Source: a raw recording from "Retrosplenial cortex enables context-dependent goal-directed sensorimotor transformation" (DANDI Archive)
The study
Thirsty head-fixed mice learn to lick for water within 1 s of a brief single-whisker deflection, but only during one of two background noises, which alternate every 20 trials; licking after a tone is always rewarded. The authors ask how context changes cortical activity flow from sensation to movement.

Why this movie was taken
It is one of many sessions, not chosen for its content. Awake mouse RD039; left dorsal cortex by widefield fluorescence through the cleared skull, single cells unresolved. GCaMP6f in layer 2/3 excitatory neurons (line inferred); brighter means more population calcium, but blood volume also alters brightness. One dF/F panel, each pixel's 25th percentile subtracted, black -2.1% to white +4.1%; no haemodynamic, motion or bleaching correction. Anterior right, lateral up, midline along the bottom; top right corner is outside the brain and may flicker. Stated pixel size 27.8 µm; 0.15 s per frame (15 raw frames averaged), 0-29.85 s. Brown noise (whisker unrewarded). Whisker deflection 2.9 s, first lick ~3.5 s, no water; whisker 12.3 s, lick ~12.9 s, no water; tone 23.3 s, lick ~23.9 s, water. Other movements are unlisted. Approximate atlas positions (x from left, y from top, %): whisker S1 (36,42), whisker S2 (34,26), auditory (26,18), tongue/jaw S1 (61,41), tongue/jaw M1 (74,52), anterolateral motor (80,66), whisker M1/M2 (70,81), retrosplenial (43,90).

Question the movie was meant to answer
Does cortical brightness change around the stimuli and licks, and if so where and when?

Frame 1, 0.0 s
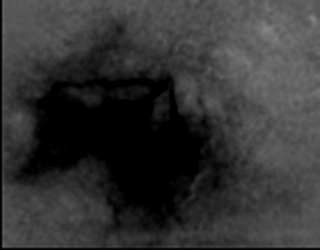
The system is the left dorsal cortex of an awake, thirsty mouse, where GCaMP6f in layer 2/3 excitatory neurons reports pooled calcium as these cells fire and receive input. From other work, a whisker deflection reaches whisker S1 through brainstem and thalamus, and S1 passes it to whisker S2 and whisker motor cortex. Tongue/jaw and anterolateral motor areas help plan and drive licking, while a tone enters through auditory cortex. The experiment asks how context gates this flow: brown noise makes whisker licks worthless, yet tone licks still pay.

No listed stimulus has arrived, but the cortex is not uniform. Whisker S1 and neighbouring posterior and medial cortex sit far below their own baseline, much of it at or under the −2.1% floor, so deeper differences there are hidden. Whisker S2 is only mildly depressed, and the frontal and tongue/jaw motor areas lie near baseline. Layer 2/3 in the dark region may be in a quiet spell, perhaps after whisking or other movement before the movie began. Increased blood volume absorbing light is an equally plausible cause, and the sharp, vessel-like edges suggest that blood or tissue motion contributes. Any whisker response will therefore have to be judged against this uneven, possibly recovering starting point.

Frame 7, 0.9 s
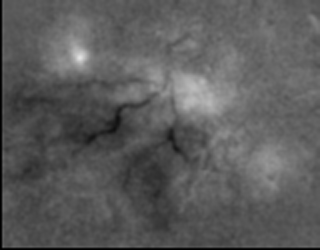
The cortex leaves its depressed state while three separate areas become active before any listed stimulus. Auditory cortex brightens by 0.5 s. Tongue/jaw S1, after a small flicker at 0.3 s, brightens broadly from 0.6 s, as does a weaker patch in or near anterolateral motor cortex. Tongue/jaw S1 peaks around 0.8 s and is already easing, while auditory cortex keeps a bright core as its surround fades. These patches match functional areas rather than vessels, so layer 2/3 calcium is the likelier source. An unlisted mouth or jaw movement could explain the sensory and motor pair; the auditory response might reflect an unlisted sound or spontaneous activity.

Whisker S1 and medial cortex return toward baseline with no focal response. The darkness retreats into thinning, branching vessels, which strengthens the case for a blood-volume or motion contribution, although rebounding neuronal activity may also help. Orofacial areas can therefore activate without a listed cue or lick, a caution for interpreting later licks.

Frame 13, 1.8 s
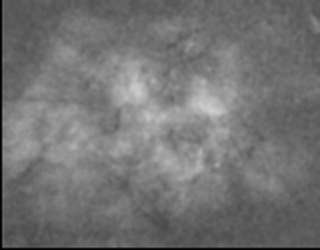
The cortex runs through a spontaneous sequence of activity, still before the whisker deflection. Recovery was not steady, as the earlier note implied: posterior cortex and adjoining whisker S1 darken again to 1.2 s, then posterior areas, probably visual, rebound within one frame by 1.4 s. Auditory cortex dims, flares more broadly around 1.5 s, then fades. At 1.7 s a compact patch appears abruptly at the anterolateral edge of whisker S1, toward S2, while tongue/jaw S1 brightens again; both are easing by 1.8 s.

Such abrupt, area-sized onsets suit synchronised layer 2/3 firing better than slower blood-volume change, although fading vessel outlines show that blood or motion still contributes. The S1 pair may reflect self-generated whisker and mouth movement, or spontaneous coupling between neighbouring sensory maps. Anterolateral motor cortex stays weak, so this sensory activity does not strongly engage it. A later whisker response must exceed this background.

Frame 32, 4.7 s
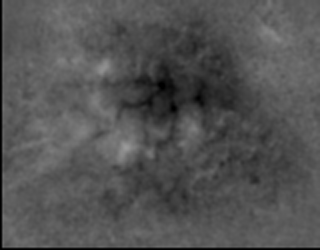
The mouse meets a whisker deflection and then makes an unrewarded lick, as its cortex passes from a probable whisker response into a broad, movement-like state. Tongue/jaw S1 is already active at 2.7 s, before the deflection. At 3.0 s, just after it, whisker S1 jumps by about 1.5%, its steepest step so far, and whisker S2 by 0.9%, while tongue/jaw S1 does not rise. In a related whisker task, S1 and S2 also respond first and orofacial cortex is briefly suppressed (PMC8285666). The rise here extends well posterior to S1, probably into visual or association cortex, and brain shift is just beginning, so it is not a pure whisker signal.

At 3.15 s, about 0.35 s before the listed lick, posterior and medial cortex brighten strongly. The strongest area becomes probable limb or trunk S1, medial to the orofacial map, which peaks near 3.8 s and persists as a compact patch at 4.2 s beside a posterior, probably visual, one. Vessels and dark anterior spots are displaced from 3.15 to about 4.1 s, so the mouse is probably moving its body before its tongue is recorded. Tongue/jaw M1 and anterolateral cortex stay weak, though this motion could obscure them.

By 4.7 s lateral somatosensory cortex has darkened, most deeply along branching vessels. Dilating vessels after activity probably explain this better than neuronal silence alone, though both may contribute.

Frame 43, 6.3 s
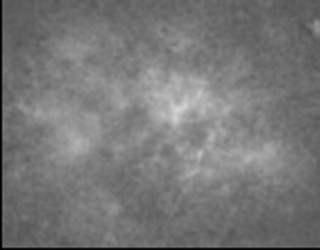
Much of the cortex drops into a shared low state after the movement-like episode, then reactivates without a listed stimulus or lick. By 5.0 s the posterior, medial and somatosensory areas have fallen together, while auditory cortex stays near baseline, much as in the opening state. The darkness lasts until 5.4 s and largely lifts by 5.7 s, lingering in posterior and medial cortex. This breadth and speed do not by themselves show a pause in layer 2/3 firing: in a calcium-insensitive GFP mouse doing the same task, somatosensory cortex sinks about as deeply 1-3 s after a lick, along dark vessels. Vessel dilation therefore probably carries much of this trough, and neuronal quiet may add to it.

Activity returns first as a compact posterior patch at 6.0 s, probably visual cortex. By 6.3 s tongue/jaw S1 and anterolateral motor cortex have brightened too, perhaps with an unlisted mouth movement or a spontaneous shift in arousal. Branches that were dark in and around tongue/jaw S1 now include bright ones, so falling blood volume or brain motion probably exaggerates that peak.

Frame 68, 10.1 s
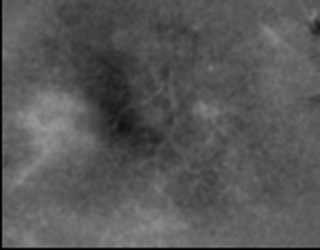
The cortex keeps cycling through area-sized activations with no listed stimulus or lick. By 6.9 s tongue/jaw S1 is broadly active and a compact patch appears in whisker S1, perhaps with self-generated face movement. Posterior, probably visual, cortex then swings alone from depressed at 7.5 s to strongly active at 8.1 s, a jump that suits synchronised layer 2/3 firing better than slow blood flow. Tongue/jaw S1 returns by 8.9 s, auditory cortex flares as a compact focus at 9.1 s, and by 9.4 s activity lies medially, probably in limb or trunk S1, with visual cortex active again.

That resembles the pattern near the first lick but is weaker, and the dark anterior spots that marked brain shift then are absent. Arousal or a smaller movement may drive it, so the pattern does not need a lick. By 10.1 s whisker S1 and adjoining S2 have fallen steeply while visual cortex stays active, pointing to regional suppression rather than a global pause. Blood volume probably adds to the drop, and the bright vessel branches, now faded, show haemodynamics or brain motion.

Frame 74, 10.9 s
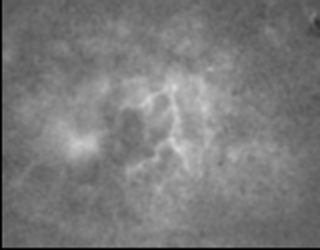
Somatosensory cortex emerges from its regional suppression without a listed stimulus, and activity spreads around whisker S1 before filling it. Whisker S1 and adjoining S2 stay low until about 10.5 s while the broad visual response fades, supporting the earlier reading of local suppression rather than a global pause. A small focus between the whisker and tongue/jaw maps appears by 10.4 s. From 10.7 s, tongue/jaw S1 and medial cortex, probably limb or trunk S1, brighten, while posterior activity condenses into a compact patch nearer whisker S1. By 10.9 s S2 and most of S1 have recovered, but a patch of whisker S1 still lags.

This may be a rebound of layer 2/3 firing, perhaps with self-generated movement. The vessel tree brightens along its branches, suggesting that reduced blood absorption adds to the rise, although brain motion is not excluded. Frontal motor areas brighten only weakly, so somatosensory activation again does not strongly engage them.

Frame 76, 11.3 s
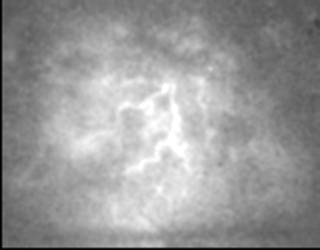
The cortex builds into its broadest shared activation of the past second, about 1 s before the next listed whisker deflection. Posterior and somatosensory areas brighten by 11.1 s along with medial cortex, and by 11.3 s activity reaches the midline, with a bright patch near retrosplenial cortex. The compact posterior focus loses its distinctness as neighbouring areas catch up. The lagging part of whisker S1 rises too but remains dimmer than its surround, so it is joining a regional upswing rather than leading it. Tongue/jaw M1 stays weak, while anterolateral and whisker motor areas brighten only modestly.

Layer 2/3 may be entering a synchronised active state with arousal or unlisted movement. The vessel tree, however, rises to the display ceiling without obvious paired dark edges, favouring vessel narrowing or falling blood volume over simple sideways motion. Less absorption probably lifts the nearby tissue signal as well. The coming whisker response will therefore start from an elevated, unstable baseline.

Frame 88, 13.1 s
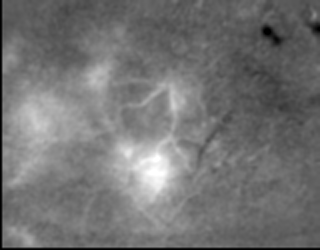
The mouse makes its second unrewarded whisker lick, and a movement-like state centred on probable limb or trunk S1 is under way before the tongue is recorded. First, the shared upswing decays by 11.8 s, leaving auditory cortex active and anterolateral motor cortex briefly brighter. At the deflection (12.3 s) whisker S1 rises by only about 0.5% from its raised baseline while most other areas dip, which may be an early whisker response but is no larger than its spontaneous steps. By 12.4 s S1 and S2 rise further, but nearly all cortex rises with them, so no focus stands out. Abrupt dark anterior spots and shifted vessels show the brain is already moving, consistent with a rapid bodily reaction.

By 12.6 s, about 0.3 s before the listed lick, the medial patch reaches the display ceiling, with posterior, probably visual, cortex active and tongue/jaw S1 modestly so. By 13.1 s most of this eases, the medial core persists, and a small patch emerges near whisker S2, perhaps from whisking or delayed sensory activity.

The resemblance to the first lick favours arousal or body movement over a signal of licking alone; the uncued episode at 9.4 s shared the pattern more weakly and without the dark spots. Anterolateral motor cortex is dim by now, but motion-related texture there makes its absence hard to trust.

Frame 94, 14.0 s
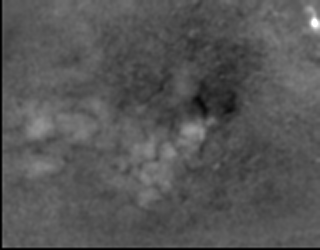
The movement-like state breaks up after the unrewarded lick, and somatosensory activity moves from the probable trunk or hindlimb map toward the mouth and forelimb maps. The medial core and the small patch near whisker S2 fade by 13.3 s. At 13.5 s a compact focus flares for about one frame at the posterior edge of tongue/jaw S1. Activity next concentrates just medial to that map, probably in forelimb S1, by 13.8 s. Feedback from continued licking or paw movement could drive this sequence; its short, local steps suit layer 2/3 firing better than blood flow.

Tongue/jaw S1 itself then darkens steeply by 14.0 s, while posterior, probably visual, cortex eases more slowly. The bright branches fade and dark vessel segments appear, so dilating vessels probably deepen that drop. The dark anterior spots vanish abruptly at 13.7 s, suggesting another brain shift. Tongue/jaw M1 and anterolateral cortex show no comparable activation, and nothing here isolates a missing-water signal.

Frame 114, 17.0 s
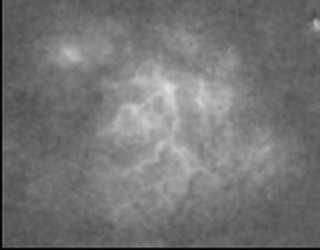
Somatosensory cortex falls into a deep trough about 1.6 s after its movement-like peak, then recovers region by region with no listed stimulus or lick. By 14.4 s the medial and tongue/jaw S1 areas are darkest, with black vessel branches. A similar drop followed the first lick, and this delay suits activity-driven vessel dilation, though neuronal quiet may add to it.

A brief focus in or near posterior whisker S1 at 14.4 s and auditory activity at 15.0 s show that neuronal quiet, if present, is not global. Whisker S1 recovers by 15.5 s while posterior and medial cortex stay low. Posterior, probably visual, cortex then jumps to strong activity by 15.9 s, fast enough to favour synchronised layer 2/3 firing.

By 17.0 s this fades and auditory cortex forms a compact focus. Tongue/jaw M1 and anterolateral cortex are modestly raised from 15.5 s. The dark branches have become bright, suggesting vessels narrowing past baseline and inflating the apparent somatosensory rise; one anterior vessel stays dark until about 16.5 s, so vessels do not recover together.

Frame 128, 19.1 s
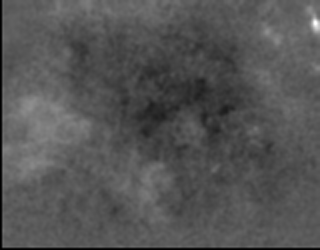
The cortex enters another movement-like state with no listed stimulus or lick, then falls quiet. Posterior, probably visual, cortex dips at 17.2 s and recovers by 17.7 s as medial cortex and a ring-like auditory area brighten. By 18.0 s activity concentrates in probable limb or trunk S1, with visual cortex active and a brief focus at the lateral edge between the whisker and tongue/jaw maps. Abrupt dark spots and bright vessel edges from 17.7 s suggest brain motion, as around the second lick, strengthening the case that body movement or arousal drives this pattern. The core is still bright at 18.6 s, after the spots have gone, so brain shift alone does not create it.

By 18.8 s activity extends anteriorly, probably into forelimb S1, while the tissue around whisker S1 is already dimmer. Somatosensory cortex then collapses by 19.1 s, leaving weak visual and medial remnants. Layer 2/3 firing ending and GCaMP6f decaying can explain the return to baseline; the slide below it, with the bright vessel tree fading from 18.3 s, also points to refilling vessels. Frontal motor areas show no matching focus.

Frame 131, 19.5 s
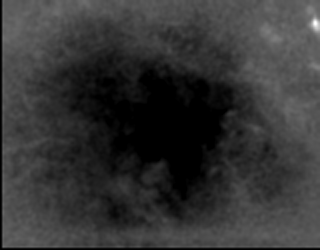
Somatosensory cortex keeps sinking far below its baseline, completing the swing that follows movement-like activity. The deficit deepens from 19.2 s between the whisker and tongue/jaw maps, including probable forelimb S1, which was active at 18.8 s. By 19.5 s it has reached the display floor there and spread into whisker S1 and a medial strip, hiding its true depth. Visual activity fades to slightly below baseline, while the small medial remnant resists.

Ending calcium transients would return tissue to baseline; going so far below needs a loss of ongoing layer 2/3 firing, absorption by incoming blood, or both. The steady descent about 0.7 s after local activity, as after both licks, favours a large vascular share. Anterolateral cortex stays near baseline and tongue/jaw M1 dims only modestly. A compact focus in or near auditory cortex at 19.2 s, fading by 19.5 s, argues against a fully global pause.

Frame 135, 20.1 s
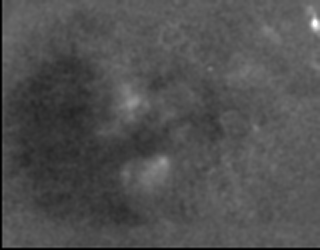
Somatosensory cortex climbs out of its trough within about 0.5 s, with no listed stimulus or lick. The deficit shrinks toward probable forelimb S1 by 19.6 s, remains deepest there at 19.8 s, and has largely lifted by 20.1 s. The medial remnant, probably limb or trunk S1, strengthens from 19.8 s with a narrow posterior companion, and a compact focus rises at the anterior part of whisker S1 by 20.0 s. Self-generated whisker or body movement could drive both, but so could spontaneous firing.

The speed of the broad recovery does not show that firing drove it, because a calcium-insensitive GFP mouse in this task shows broad rises as steep. The compact foci, which do not follow vessels, are better evidence that layer 2/3 firing has resumed. Posterior, probably visual, cortex instead darkens through 19.6 s and stays moderately low, so the areas recover separately. Its later decline may reflect local quiet or delayed blood inflow after its own activity. Frontal motor areas settle near baseline without a strong focus.

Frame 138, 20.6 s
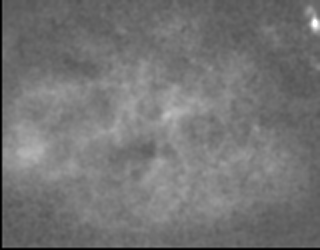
The cortex switches from separate local foci into a broad, moderate active state within about 0.3 s, with no listed stimulus or lick. Whisker S1 leads: its anterior focus strengthens at 20.3 s as a second appears between the whisker and tongue/jaw maps. By 20.4 s whisker S1 is broadly active, and posterior, probably visual, cortex has jumped from below baseline to a patch near its far edge. Medial cortex, reaching toward whisker M1/M2, rises with it, submerging the medial limb or trunk focus.

By 20.6 s the anterior focus of whisker S1 is easing while visual cortex still climbs and the second focus persists. Self-generated whisking followed by arousal could explain this order, as could a spontaneous state change. The visual jump suits resumed layer 2/3 firing, but it does not tell whether local quiet or delayed blood inflow caused the low before it. A thin, vessel-like bright line beside whisker S1 suggests some blood contribution. A dim strip medial to whisker S1 lags, and tongue/jaw M1 and anterolateral cortex show no strong focus.

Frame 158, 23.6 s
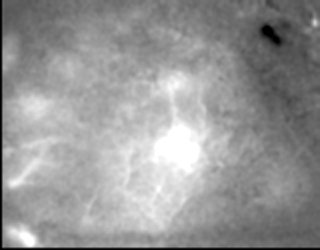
The cortex answers the rewarded tone with a brief auditory response that leads into a strong movement-like state, both before the first listed lick. Before that, the broad active state peaks near 21.0 s and subsides by 21.6 s, leaving whisker S1 and medial patches. Posterior, probably visual, cortex stays active through 22.1 s, falls, flashes once at 22.8 s and is dim by 23.1 s as somatosensory cortex rises modestly. The persistent bright vessel tree suggests low blood absorption exaggerates that rise.

At 23.4 s, within about 0.25 s of tone onset, auditory cortex jumps by about 2% as a distinct focus, its steepest step so far, and is already easing by 23.6 s. Medial cortex, including retrosplenial, brightens in the same step. Probable limb S1, medial to the orofacial map, rises with it but peaks a step later, exceeding the display ceiling at 23.6 s, 0.3 s before the lick. A smaller focus lies between the whisker and tongue/jaw maps, and visual cortex is active again. Posterior streaks and a dark anterior spot from 23.4 s show brain shift, so the mouse is probably moving before its tongue reaches the spout.

The same core accompanied both whisker licks, so it is neither whisker-specific nor caused by water. Anterolateral cortex has no strong peak.

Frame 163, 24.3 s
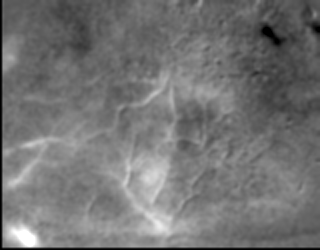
The movement-like state collapses as licking begins, and water delivery brings no second burst. Probable limb S1 shrinks at 23.7 s and loses its core by 23.9 s, the listed lick time; the focus between the whisker and tongue/jaw maps shifts slightly toward the mouth map, then fades by 24.3 s. Posterior, probably visual, activity fades more gradually. A compact patch posteromedial to the former core persists, perhaps trunk or hindlimb S1, as after the first lick.

Tissue between the vessels darkens while the vessels stay bright, first weakly near whisker S1, then in the anterior part of the former core and toward tongue/jaw S1. Layer 2/3 firing ending and GCaMP6f decaying can explain much of this. However, a calcium-insensitive GFP mouse also darkens between bright, displaced vessels about 1 s after it starts to lick, so blood inflow may already contribute.

A weak band in anterolateral and whisker motor cortex from 23.7 to 24.0 s could relate to licking, but coarse anterior texture shows brain motion. Auditory cortex has returned to baseline by 23.9 s and slips below it, so its tone response is not sustained.

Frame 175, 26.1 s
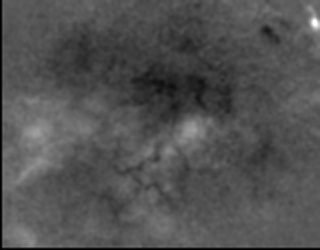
The cortex splits after the rewarded lick: orofacial areas sink while posterior and medial areas are active again. Posterior, probably visual, cortex brightens by 24.9 s as the tissue around tongue/jaw S1 darkens. Vessels there turn from bright to dark by 25.2 s and stay dark once the motion texture clears, so vessel dilation after the movement-like peak probably deepens this trough, as after both whisker licks.

The motion texture and most bright vessels vanish together between 25.2 and 25.5 s, so the mouse has probably ended a movement bout, plausibly drinking, and the vessel brightness during that bout came largely from brain shift.

A small focus near whisker S2 appears at 25.5 s, then activity spreads across visual, medial and probable limb S1 by 25.8 s. Most of it collapses by 26.1 s, leaving a compact focus just medial to tongue/jaw S1, probably forelimb S1. The dark anterior spot returns faintly at 26.1 s, which favours renewed paw or post-lick body movement; nothing isolates a reward signal.

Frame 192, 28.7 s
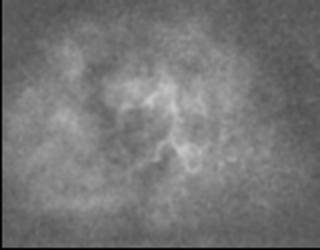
The cortex recovers from its post-lick trough area by area, with no listed stimulus or lick. Probable forelimb S1 strengthens to an intense, compact peak at 26.3-26.4 s while a dark anterior spot again marks brain shift, so a paw or body movement is likely; it is fading by 26.6 s as the orofacial deficit lifts. Medial cortex meanwhile sinks deeply with black vessel branches. That drop follows the medial burst by about 0.8 s, again suggesting vessel dilation, perhaps with neuronal quiet.

Forelimb S1 is quiet by 27.0 s, when a modest patch appears in or near tongue/jaw M1, perhaps with mouth or paw movement. Auditory cortex then produces an intense burst at 27.6-27.8 s, about as strong as its tone response and at nearly the same spot, and it largely fades by 28.2 s. This speed and compactness favour synchronised layer 2/3 firing, either spontaneous or driven by an unlisted sound.

By 28.7 s posterior and somatosensory cortex rise broadly, though part of whisker S1 lags. The vessel tree has brightened gradually without motion texture, so vessels narrowing past baseline likely inflate this rise.

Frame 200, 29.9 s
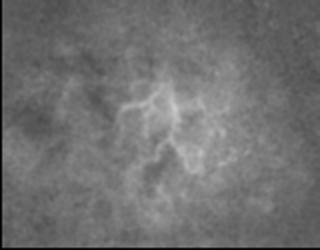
The cortex's shared rise breaks apart, with no listed stimulus or lick: posterior, probably visual, cortex shuts off while somatosensory cortex stays active but slowly declines. Posterior activity peaks at 28.8 s and collapses by 29.1 s, just as a patch between whisker S1 and S2 reaches its brightest. Whisker S1 and tongue/jaw S1 crest a little earlier, near 28.9 s, then ease together. Posteromedial cortex rebounds only briefly at 29.3 s; the lateral posterior deficit outlasts it and is only partly lifting at 29.9 s.

Self-generated whisking could drive the S1-S2 patch, but so could spontaneous firing. That patch fades by 29.9 s while the vessel tree stays bright, so layer 2/3 firing probably produced much of its rise, with low blood absorption lifting the wider somatosensory signal.

Across the movie, the first whisker deflection and the tone were each followed by a fast rise in the matching sensory area, and strong limb-centred activity accompanied all three cued licks. Similar uncued episodes, brain motion and vascular swings still prevent a reward-specific or context-specific reading.

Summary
Layer 2/3 excitatory neurons across the left dorsal cortex fire in area-sized groups, and GCaMP6f reports their pooled calcium beneath a changing layer of blood absorption. The cortex began in a deep posterior, whisker S1 and medial trough (0.0 s), then cycled through spontaneous auditory, tongue/jaw S1 and probable visual activations. Whisker S1 and S2 jumped just after the first deflection (3.0 s), and auditory cortex just after the tone (23.4 s). A movement-like state centred on probable limb or trunk S1, with posterior cortex, then developed before each cued lick (from 3.15, 12.5 and 23.4 s) as the brain shifted. A similar state with brain shift arose without a listed event near 18.0 s, and a weaker one without obvious shift near 9.4 s. Troughs followed most of these episodes, deepest around 4.7-5.4, 14.4, 19.5 and 25.2 s, although at 10.1 s whisker S1 and S2 sank while visual cortex stayed active. Vessels that had darkened later shone bright (17.0, 29.9 s). Firing, probable vessel dilation and brain motion all shaped these swings, in proportions this movie cannot fix.

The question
Yes for where and when, only partly for why. At 3.0 s whisker S1 rises by about 1.5% and S2 by 0.9%, though the rise also extends posteriorly. At 12.3 s whisker S1 rises by only about 0.5% on a raised baseline, too little to separate from spontaneous steps. At 23.4 s auditory cortex rises by about 2% as a distinct, brief focus. Probable limb or trunk S1 and posterior cortex follow, strong by 3.15, 12.6 and 23.6 s, each about 0.3 s before the listed lick. Anterolateral motor cortex never peaks strongly, and somatosensory darkening follows within about 1-2 s. Because uncued episodes look similar and a calcium-insensitive GFP mouse shows comparably deep troughs after licking, movement and blood may explain much of the later pattern. With three cues in one context, this movie cannot isolate lick, reward or context effects.

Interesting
1. Probable limb or trunk S1 forms a recurring core with and without cues, and leads all three cued licks. The body may brace or the paws move before the tongue does. At 18.6 s the core outlasts the visible brain shift, so motion alone does not create it. The recurrence is fairly certain, the cause is not. Body video aligned to many cued and uncued episodes, with localiser stimulation to confirm the map, would test it.

2. Vessels and tissue darken after activity, then vessels turn bright, suggesting dilation followed by narrowing past baseline. The GFP mouse shows both dark and bright vessels and equally fast broad swings, so I am fairly sure blood and motion contribute, but quiet firing could add to the troughs. Interleaved 405 nm or reflectance imaging in the same mouse would separate them.

3. Posterior, probably visual, cortex switches on and off apart from somatosensory cortex (8.1, 15.9, 20.4, 29.1 s), and auditory cortex bursts at 27.6 s, without a listed sound, about as strongly as after the tone and at nearly the same spot. Local spontaneous states or unlisted stimuli could drive these. The independence is fairly certain, the origin unknown. Sound recordings, pupil tracking and electrodes in both areas would help.

